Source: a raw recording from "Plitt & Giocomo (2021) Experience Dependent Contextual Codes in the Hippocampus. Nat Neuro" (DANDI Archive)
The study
Head-fixed mice run along virtual-reality linear tracks whose appearance can be blended between two extremes (morph 0 and morph 1), while hippocampal CA1 is imaged through an implanted cannula. The authors ask how prior experience bears on how CA1 represents position and context.

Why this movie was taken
It is one of many sessions collected to compare training groups; nobody chose it for what it shows. Awake male mouse R2 (CaMKII-cre) is in the rare morph group, trained largely on the two extremes. Two-photon imaging of GCaMP6f in excitatory neurons of the CA1 pyramidal layer; it brightens when calcium rises. Left: fluorescence. Right: same field, rise above each pixel's clip median divided by local noise; active cells are bright spots, fine speckle is noise. The clip lasts 44.95 s, 140 frames, about 0.32 s apart (5 raw frames averaged, then smoothed over neighbours, so fast events are blurred). Rigidly aligned; scale not recorded. Lap 47 (morph 1) ends at 0.8 s; lap 48 (morph 0) 2.8-19.1 s; lap 49 (morph 1) 21.0-38.4 s; lap 50 (morph 1) from 40.9 s. Rewards at 13.2 and 32.0 s, with near-stops around them.

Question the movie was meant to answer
Which cells, if any, brighten, when, and does this relate to track position, morph, running or reward?

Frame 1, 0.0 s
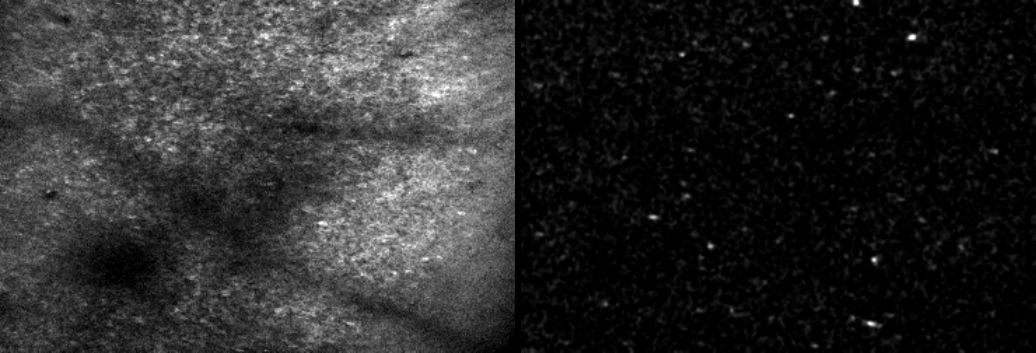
CA1 pyramidal neurons lie densely packed in the sheet imaged here, and GCaMP6f reports the calcium that enters each soma mainly when it fires, especially in bursts. In other CA1 recordings, excitatory drive from CA3 and entorhinal cortex, shaped by local inhibition, makes a minority of these cells fire at particular places on a track; many change their place or rate when the surroundings change. Alternating the two extreme morphs tests whether this population uses separate codes for them, and reward stops may recruit other cells.

The mouse is now within the last second of lap 47, in morph 1, and the population is in a sparse state. Out of a field crowded with labelled cells, only about half a dozen compact spots rise clearly above their own clip median, scattered rather than clustered, as expected in CA1, where neighbouring cells need not share place fields. These are probably somata whose calcium is still raised by recent spikes; they could be end-of-track place cells, but one frame cannot separate position from morph, running or chance firing. The dark branching bands are probably shadows of blood vessels, and the dim patches may lie outside the cell layer, so silence there is uninformative.

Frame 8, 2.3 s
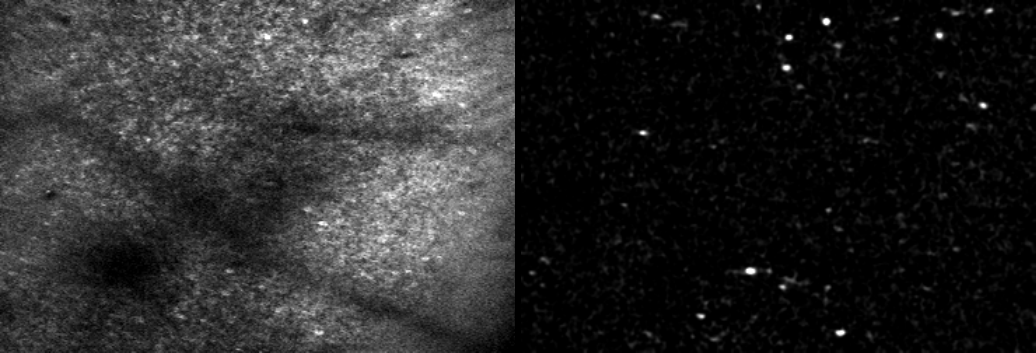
CA1 hands activity from one small set of neurons to another as the mouse finishes lap 47 and enters the gap before lap 48. Most somata raised at the start are dimming by 0.6 s, as expected once firing stops and calcium is cleared, and none is among the bright ones now. The next cells come on in staggered fashion across the boundary: two are already climbing at 0.6 s, before the lap ends at 0.8 s, and about ten are raised by 1.0 s. Two mid-field cells flash and fade within about 0.6 s, a pair near the edge of the field peaks at 1.3-1.6 s and is weaker by 2.3 s, and another climbs from 1.6 s and remains strong. Several more join only in the latest frames, making about ten scattered active cells.

The staggered onsets suggest sequential recruitment rather than one synchronous burst. The mouse keeps running at about 36-41 cm/s, so a change in running is an unlikely driver; a position code for the lap end, or loss of the track scene, fits better. Recurrence of the same cells in the gaps at 19.1 and 38.4 s would favour a boundary-linked response over chance firing.

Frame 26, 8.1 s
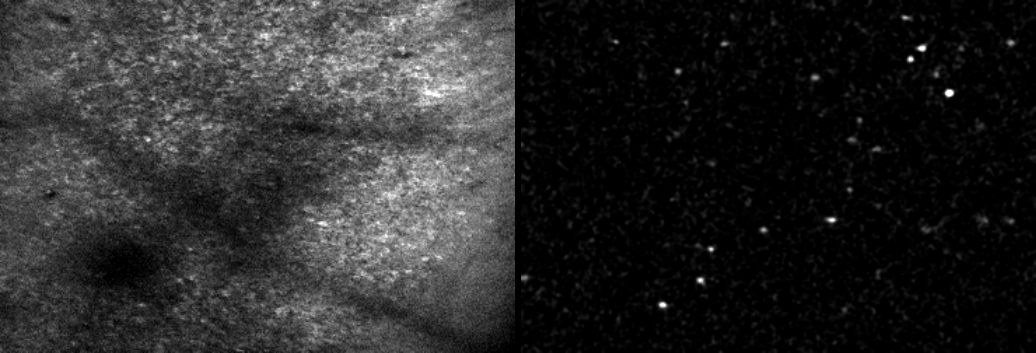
CA1 passes activity through a succession of small neuronal sets as the mouse starts lap 48 in morph 0. The boundary set collapses quickly: nearly all its bright cells, including the one that had climbed most strongly, are dim by 3.2 s, and none is bright now. The handovers then overlap. Two cells faint at 3.2 s are stronger at 4.2 s; two others, weak at 4.2 s, peak at 5.2 s; another pair lasts from 6.1 to 7.1 s. By 8.1 s about seven scattered, mostly new cells are active.

Individual calcium rises thus last roughly 1-2 s, as expected if short firing bouts were followed by GCaMP6f decay. Place cells with staggered fields would produce such a relay, but so could cells firing at unrelated moments. This clip contains no second morph 0 lap, so it cannot show whether the order repeats in that context; matching positions on lap 49 can only test whether these cells also fire in morph 1.

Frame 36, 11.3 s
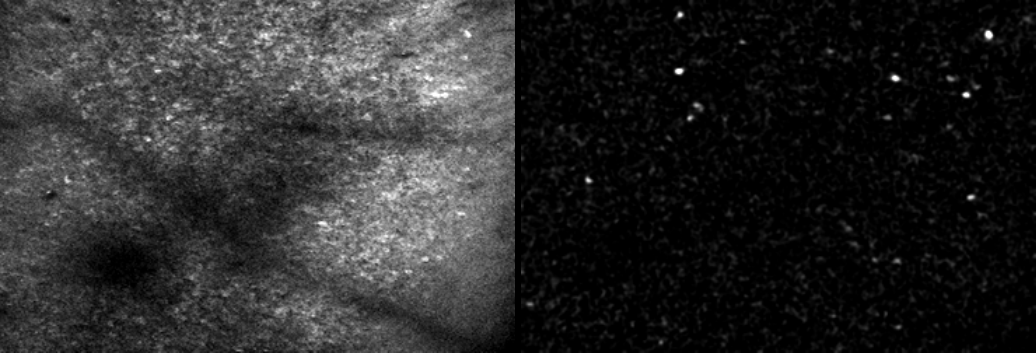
CA1 keeps passing activity between small groups of neurons along the morph 0 track, then recruits a larger group with the mouse about 45 cm from the 13.2 s reward. The 8.1 s set fades at different rates. Most of its bright cells are dim by 8.7 s, while one lasts to 9.1 s, probably having fired more or later. Other cells take over from 8.4 s. An edge cell holds from 8.7 to 10.0 s, and two more peak in turn at about 10.3 and 10.7 s, when few others are bright. By 11.3 s about seven scattered somata stand out. Most were at or near noise at 10.7 s, although stronger background speckle means a slight focus shift could exaggerate this step.

One of the seven was bright at 8.4-9.1 s and another at 9.4-9.7 s; both dimmed by 10.3 s and then brightened again. They fired in two bouts, which a single compact place field would not readily explain. The late recruitment comes as the mouse eases from about 32 to 26 cm/s, but it has been licking since 4.4 s, so licking onset did not trigger it. Pre-reward position, slowing or anticipation could. If it recurs before the 32.0 s reward, in morph 1, that would favour a reward-approach signal.

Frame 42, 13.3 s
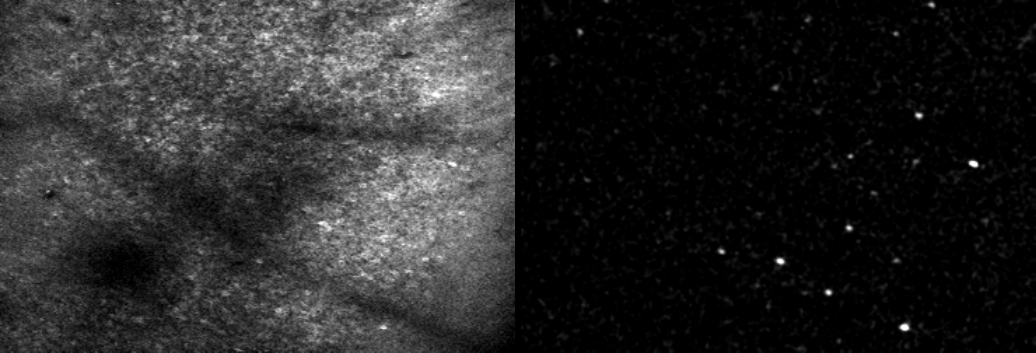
CA1 keeps replacing one small ensemble with another as the mouse approaches the 13.2 s reward, instead of holding a fixed reward-approach group. The seven cells raised at 11.3 s have nearly all faded by 12.3 s. A second wave starts at 11.6-12.0 s, and one of its cells stays strong from 11.6 to 12.9 s. Others peak around 12.6-12.9 s and are weakening by 13.3 s, when three different somata are brightest.

The last three look reward-linked, but each is already faintly visible at 12.9 s. Either they began firing before reward, or smoothing across frames has spread a later onset backwards, so they cannot yet be called reward responses. The 11.3 s group now looks like one step in the relay more than a lasting pre-reward state. The mouse is slowing but still covers about 27 cm between 12.0 s and the reward, so position, falling speed and time to reward all change together and any of them could drive the turnover. Which cells stay active through the near-stop should help separate these.

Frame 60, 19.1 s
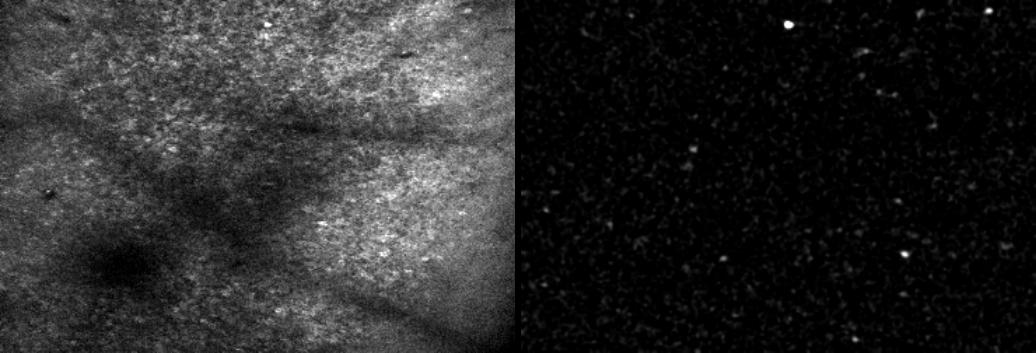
CA1 does not hold a lasting ensemble after reward: activity dwindles to near silence, then returns in different cells. Of the three somata brightest at 13.3 s, one is almost dark by 14.2 s. The other two fade more slowly, one levelling off and one brightening again at 14.9-15.2 s, so they probably fired a little more during the near-stop as well as around reward. A few other cells, one strong, appear at 13.9-14.2 s and are dim by 15.2 s, and at 16.2 s only one soma stands out clearly.

About six scattered neurons come on from 16.5 s, are bright at 17.1 s and dim by 18.1 s as others replace them. The lull follows the mouse's movement: it averages only 2 cm/s from 14 to 16 s, at one place on the track, and 46 cm/s over the next 2 s. Resumed running through late-track positions therefore probably drives the return, though speed and position resume together. The whole field also dims slightly in the lull, so a small focus shift may exaggerate it. Lap 48 is only just ending, so boundary recurrence remains untested.

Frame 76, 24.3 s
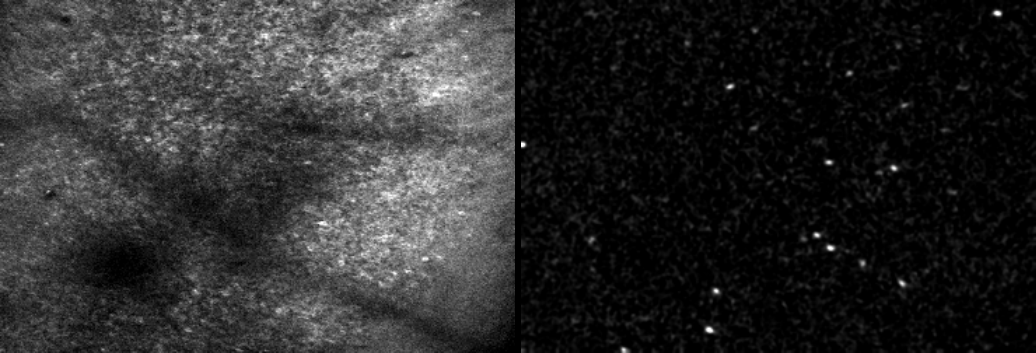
CA1 keeps up its relay through the gap between laps and into lap 49 in morph 1, so no single ensemble carries the transition. The strongest cells of 19.1 s are dim by 20.0 s, and one soma that was faint then becomes bright in the gap and fades by 20.7 s as others take over. A few cells repeat: one lower-field soma raised from 2.3 to 3.2 s, around the start of lap 48, rises again at 20.4-21.0 s, just before lap 49, and two or three others also return. Most strong cells of the first gap stay silent, so the two gaps, which follow opposite morphs, share only a small boundary-linked group.

Once the lap starts at 21.0 s, a new group is active by 21.3-21.7 s. About four of its members had fired at nearly the same place in the first 30 cm of lap 48, but most had not. One member peaks at 22.6 s and is still faintly raised at 24.3 s, while another stays strong to 22.6 s and is gone by 23.3 s. Two cells just rising at 22.6 s then dominate at 23.3 s. These overlapping rises would fit staggered place fields.

By 24.3 s about ten scattered somata are bright, most not evident a second earlier. They may share an early-track position or a burst, although stronger speckle suggests a focus shift could exaggerate the step.

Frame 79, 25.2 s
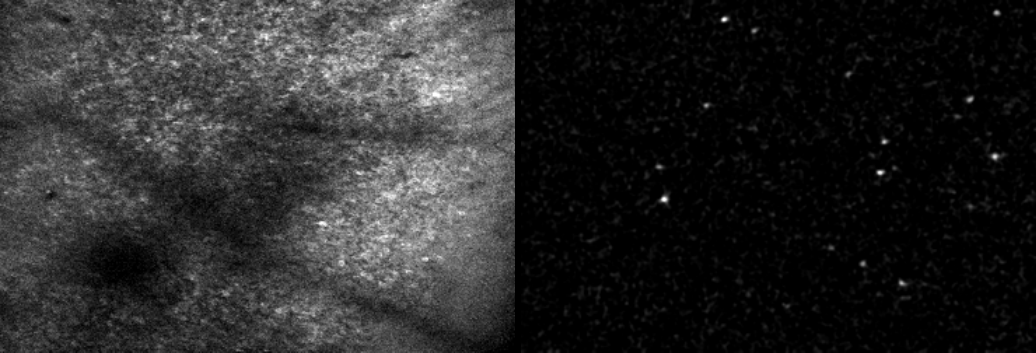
CA1 is handing activity on cell by cell about 4 s into lap 49, in morph 1. The group raised at 24.3 s comes apart gradually. Several members are at or near noise by 24.6-24.9 s, while one, only moderate at 24.3 s, climbs to a peak at 24.6-24.9 s before weakening. Another stays modestly raised throughout, so spiking probably differed in timing and amount among these cells. Two somata are clearest at 24.6 s and gone or barely detectable by 25.2 s, while one elsewhere in the field peaks at 24.9 s.

By 25.2 s several more cells are rising, although background speckle has fallen, so a focus shift is an unlikely cause. One brightens as its close neighbour fades, consistent with nearby pyramidal cells firing independently. These staggered peaks make a single synchronous burst less likely for the 24.3 s group and would suit successive place fields, but one pass cannot exclude unrelated firing or a dependence on running speed.

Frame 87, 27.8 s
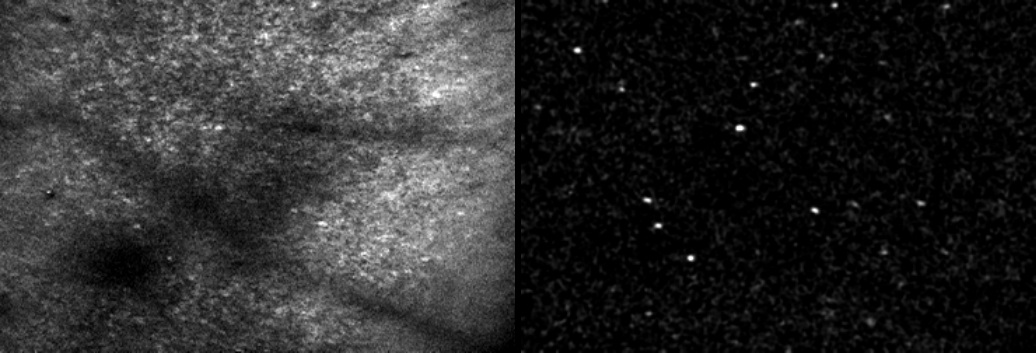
CA1 continues its relay through the middle of lap 49 in morph 1, with overlapping groups. Most cells raised at 25.2 s are dim by 26.2 s, when another scattered set is strong. Its members then separate in time: one near the field's edge fades from 26.5 s, while another stays bright from 26.2 to 27.5 s, probably through longer or repeated firing. More cells join by 26.8 s, including a mid-field soma that peaks near 27.5 s and is still strong at 27.8 s, bright enough to stand out in the unprocessed fluorescence.

Two apparently abutting cells show the finest handover: one is strong to 26.5 s, both are moderate at 26.8 s, and only the second is bright at 27.5 s. That supports independent tuning of neighbours, as place cells would show.

By 27.8 s several cells drop together as a few others appear. Stronger speckle leaves some role for focus shift, but the mixed rises and falls favour real turnover.

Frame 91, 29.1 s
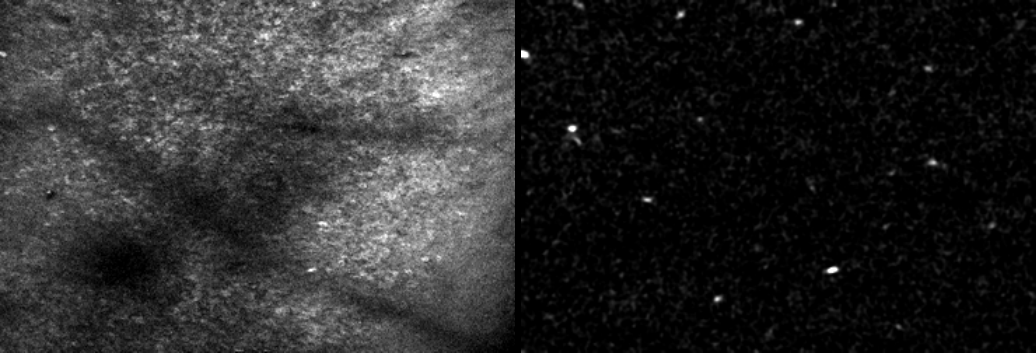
CA1 carries the relay toward the 32.0 s reward, still about 3 s away, with each neuron keeping its own time course. Most cells bright at 27.8 s are gone or nearly so by 28.5 s. The strong mid-field soma drops to noise by 28.1 s, a fall fast enough for GCaMP6f that a slight focus shift may have helped. Another cell brightens over the same step, stays strong to 28.5 s and then fades, so firing probably continued there while its close neighbour fell silent.

Their successors are staggered: one soma is faint at 28.1 s and strong from 28.5 s, another climbs from faint at 28.5 s to among the brightest by 29.1 s, and one at the field's edge appears only at 28.8 s. A short curved signal beside the first could be a proximal dendrite or the rim of a neighbouring cell.

This would suit successive place fields, but no common reward-approach group has yet formed.

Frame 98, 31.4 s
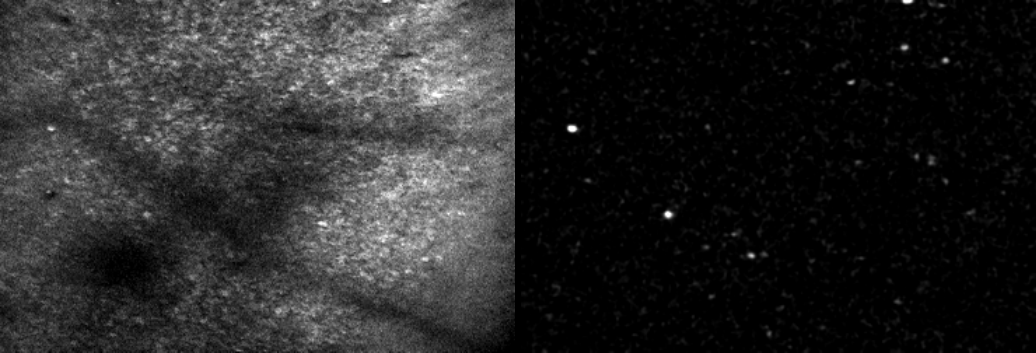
CA1 narrows to fewer strong cells as the mouse comes within about 0.6 s of reward, and some now stay active longer than most earlier relay members. One soma, bright since 28.5 s, strengthens from 29.8 s and is still strong at 31.4 s. Nearly 3 s without full decay implies repeated firing. The mouse is slowing, from about 23 cm/s at 28-30 s to 15 cm/s at 30-32 s, so a place cell would linger in its field and produce this, but reward anticipation would too.

Turnover continues around it: two cells strong at 29.1 s fade at different times, one by 29.8 s and the edge cell only by 31.0 s. A mid-field soma climbs from 30.4 s to a plateau at 31.0-31.4 s. The same soma fired at 12.0-12.9 s, before the first reward and at a similar place in morph 0, so it may mark the reward approach in both contexts. It is the only strong repeat, and onsets remain staggered, so no shared reward-approach ensemble forms. Another cell is bright only at 30.7-31.0 s, and a few more appear from 31.0 s.

The curved signal beside the persistent soma vanishes by 30.4 s as that soma strengthens, making a neighbouring cell likelier than its own dendrite.

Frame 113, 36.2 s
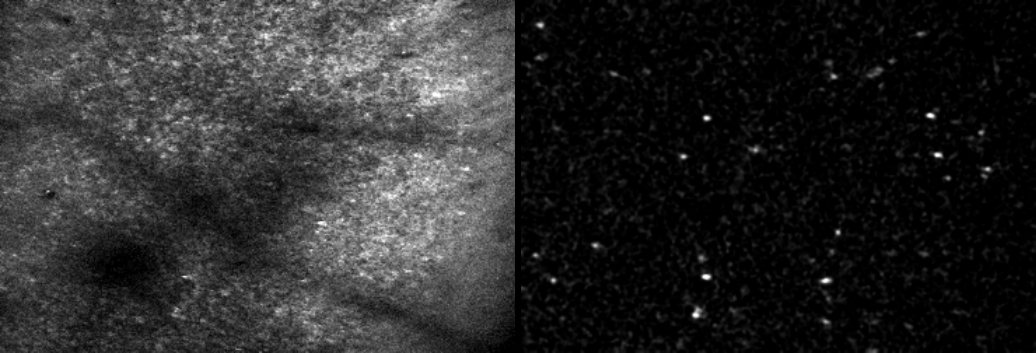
CA1 activity dwindles after the 32.0 s reward and then returns in different cells, much as it did after the first reward. The soma active since 28.5 s weakens from 31.7 s and has nearly faded by 32.3 s, so it fits the approach position or anticipation better than consumption. The mid-field soma stays strong to 32.7 s and is gone by 33.6 s, but it began rising before reward. Another soma, modest at 31.4 s, stays strong from 31.7 to 34.6 s and is gone by 35.2 s. This suggests repeated firing, perhaps from a place cell held in its field while the mouse stands still from 32 to 34 s, or from a cell tuned to stopping or reward.

Few other cells are clear at 33.6-34.3 s. The return begins by 34.6 s, when two different somata are strong; two more brighten by 35.6 s, and about a dozen others appear by 36.2 s. After both rewards cells return as running resumes, roughly 2.5-3.5 s later and in opposite morphs, which makes movement a likelier common driver than context. None of the clear rebound cells after the first reward is among those seen here, so running restores activity without recalling one fixed set. Stronger speckle means motion could exaggerate the latest rise.

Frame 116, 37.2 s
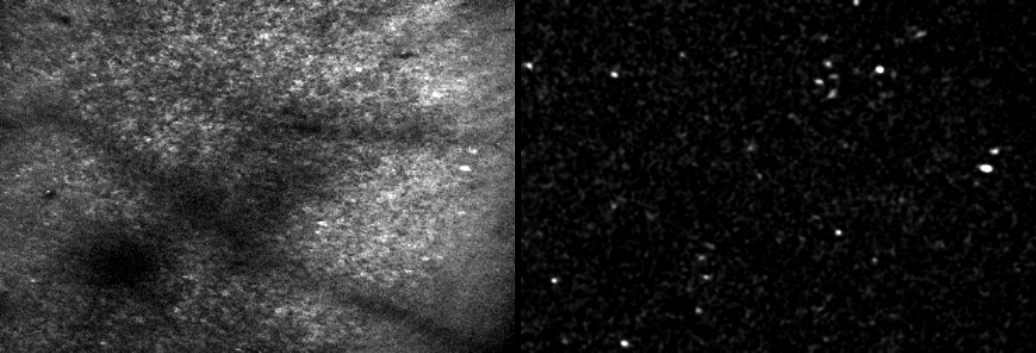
CA1 is again passing activity between cells, now over the last stretch of lap 49 in morph 1, after the post-reward lull. The group raised at 36.2 s comes apart at different rates: two somata near the field's edge weaken by 36.5 s and are gone by 36.9 s, while a mid-field cell holds to 36.5 s before fading. Others were only beginning to fire. A faint edge cell is strong by 36.5 s and stays so, bright enough to show in the unprocessed fluorescence, probably reflecting a vigorous or repeated burst. Its close neighbour joins only from 36.9 s; that neighbour and another edge cell raised at 36.9-37.2 s were also raised in the last second of lap 47, in the same morph.

These separate rises and decays make motion a less likely explanation for the 36.2 s rebound. A tight cluster of several small signals also shows staggered timing, which argues against one shared local input.

The mouse now runs at a fairly steady 39 cm/s, so turnover at nearly constant speed fits successive late-track place fields better than speed-related firing, and the cells shared with lap 47 point the same way.

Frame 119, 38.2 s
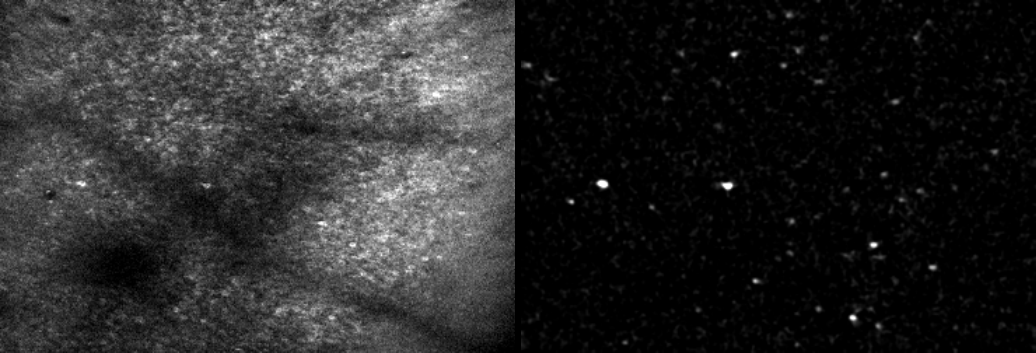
CA1 replaces nearly the whole active set in the last second of lap 49, in morph 1. The strong edge cell and its close neighbour dim together by 37.8 s and are at or near noise by 38.2 s, so they differed more in onset than in offset. Within the tight cluster, one soma strengthens to 37.5-37.8 s while the others fade, which supports separate neurons firing independently.

Their successors are staggered. One soma, modest at 37.5 s, is strong from 37.8 s; another, faint at 37.8 s, matches it by 38.2 s, and both stand out in the unprocessed fluorescence, suggesting vigorous bursts. Several weaker cells climb over the same steps, and two of these lower-field somata also climbed at 0.6-1.0 s, around the end of lap 47 in the same morph. The end of lap 48, in morph 0, recruited neither.

The first strong cell rises 0.6-0.9 s before the lap ends, at a steady 40 cm/s, so neither loss of the track scene nor a change of speed probably triggered it. End-of-track fields fit better. The repeats suggest that some of these fields belong to morph 1, although the two strongest cells were faint or silent at the end of lap 47, so recurrence is partial.

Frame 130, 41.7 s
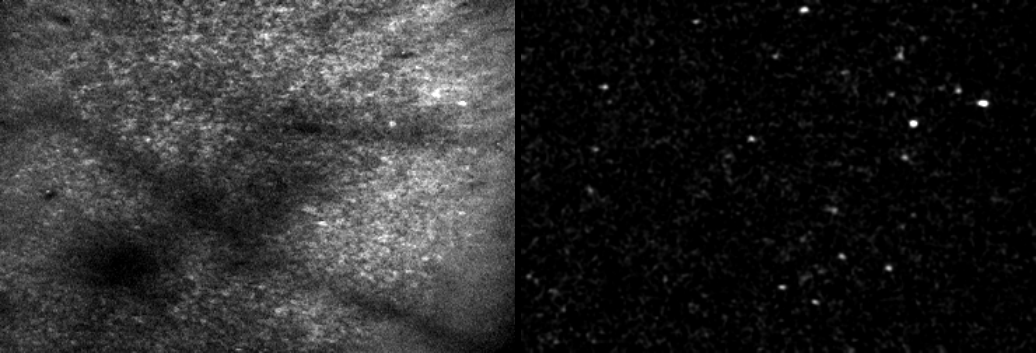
In the gap after lap 49, CA1 repeats much of the sequence it showed in the gap after lap 47, also morph 1, and as lap 50 begins it recruits cells that opened lap 49. Of the two strong cells at 38.2 s, one is gone by 38.8 s and the other by 39.1 s. Their successors come on from 38.5 s, and one peaks near 39.5 s before others take over by 40.1-40.4 s. About a dozen of the cells active across this boundary also fired in the first gap, mostly in the same order: two mid-field cells peak about 0.4-0.5 s after both laps end, and an edge pair follows. Few of them fired in the gap after lap 48, so this activity may depend on the morph just left.

One lower-field soma behaves differently: bright at 39.5-40.1 s, it weakens at 40.4 s and brightens again at 41.1 s. It fired before or at the start of both earlier laps too, so it looks linked to the lap start whatever the morph.

Only two cells stand out at 41.1 s, but about ten do by 41.7 s, mostly new. At least four of these were also raised at 21.7 s, the same delay and distance, about 25 cm, into lap 49. Running stays near 40 cm/s throughout. Early-track place fields now have direct support, and most of these cells were weak or silent there in morph 0.

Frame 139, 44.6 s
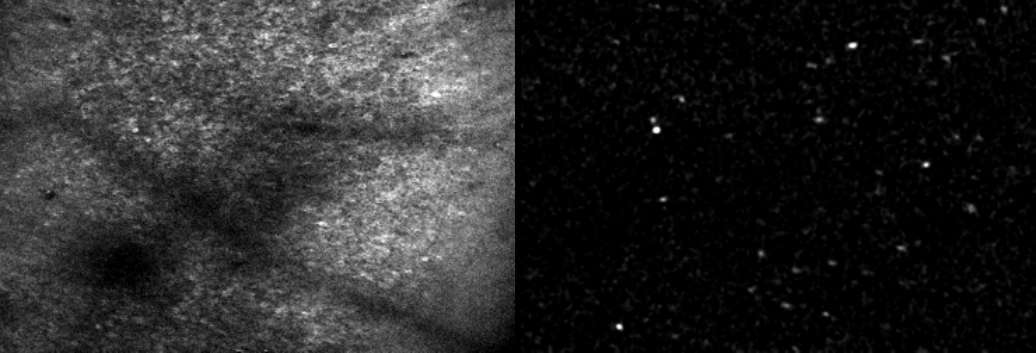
CA1 repeats in lap 50 a sequence it ran in lap 49, the previous morph 1 lap. The two strongest somata of 41.7 s hold to 42.0 s and are nearly gone by 42.7 s. Another, faint at 41.7 s, is strong from 42.0 to 42.7 s, then falls to near noise by 43.3 s. A cell at the lower edge, faint at 42.0 s, is brightest at 42.7 s and fades slowly to 44.0 s, suggesting a vigorous burst followed by calcium clearance. Two cells that dominated at 23.3 s in lap 49 dominate again at 42.7 s, at about 70-95 cm in both laps. Several from 24 s return at 43.3-43.7 s, near 110-130 cm, and by 44.6 s a mostly new set of about four is bright.

Of about 35 clearly active cells by 44.0 s, 17 had fired over the matching stretch of lap 49, where about five would be expected by chance, and the shared cells peak in nearly the same order and places. Only five had fired over that stretch of lap 48, no more than chance. Focus shift or unrelated firing would not produce this ordered repeat. It supports successive place fields and a largely different population in morph 0, although a single morph 0 lap cannot separate morph coding from unreliable firing.

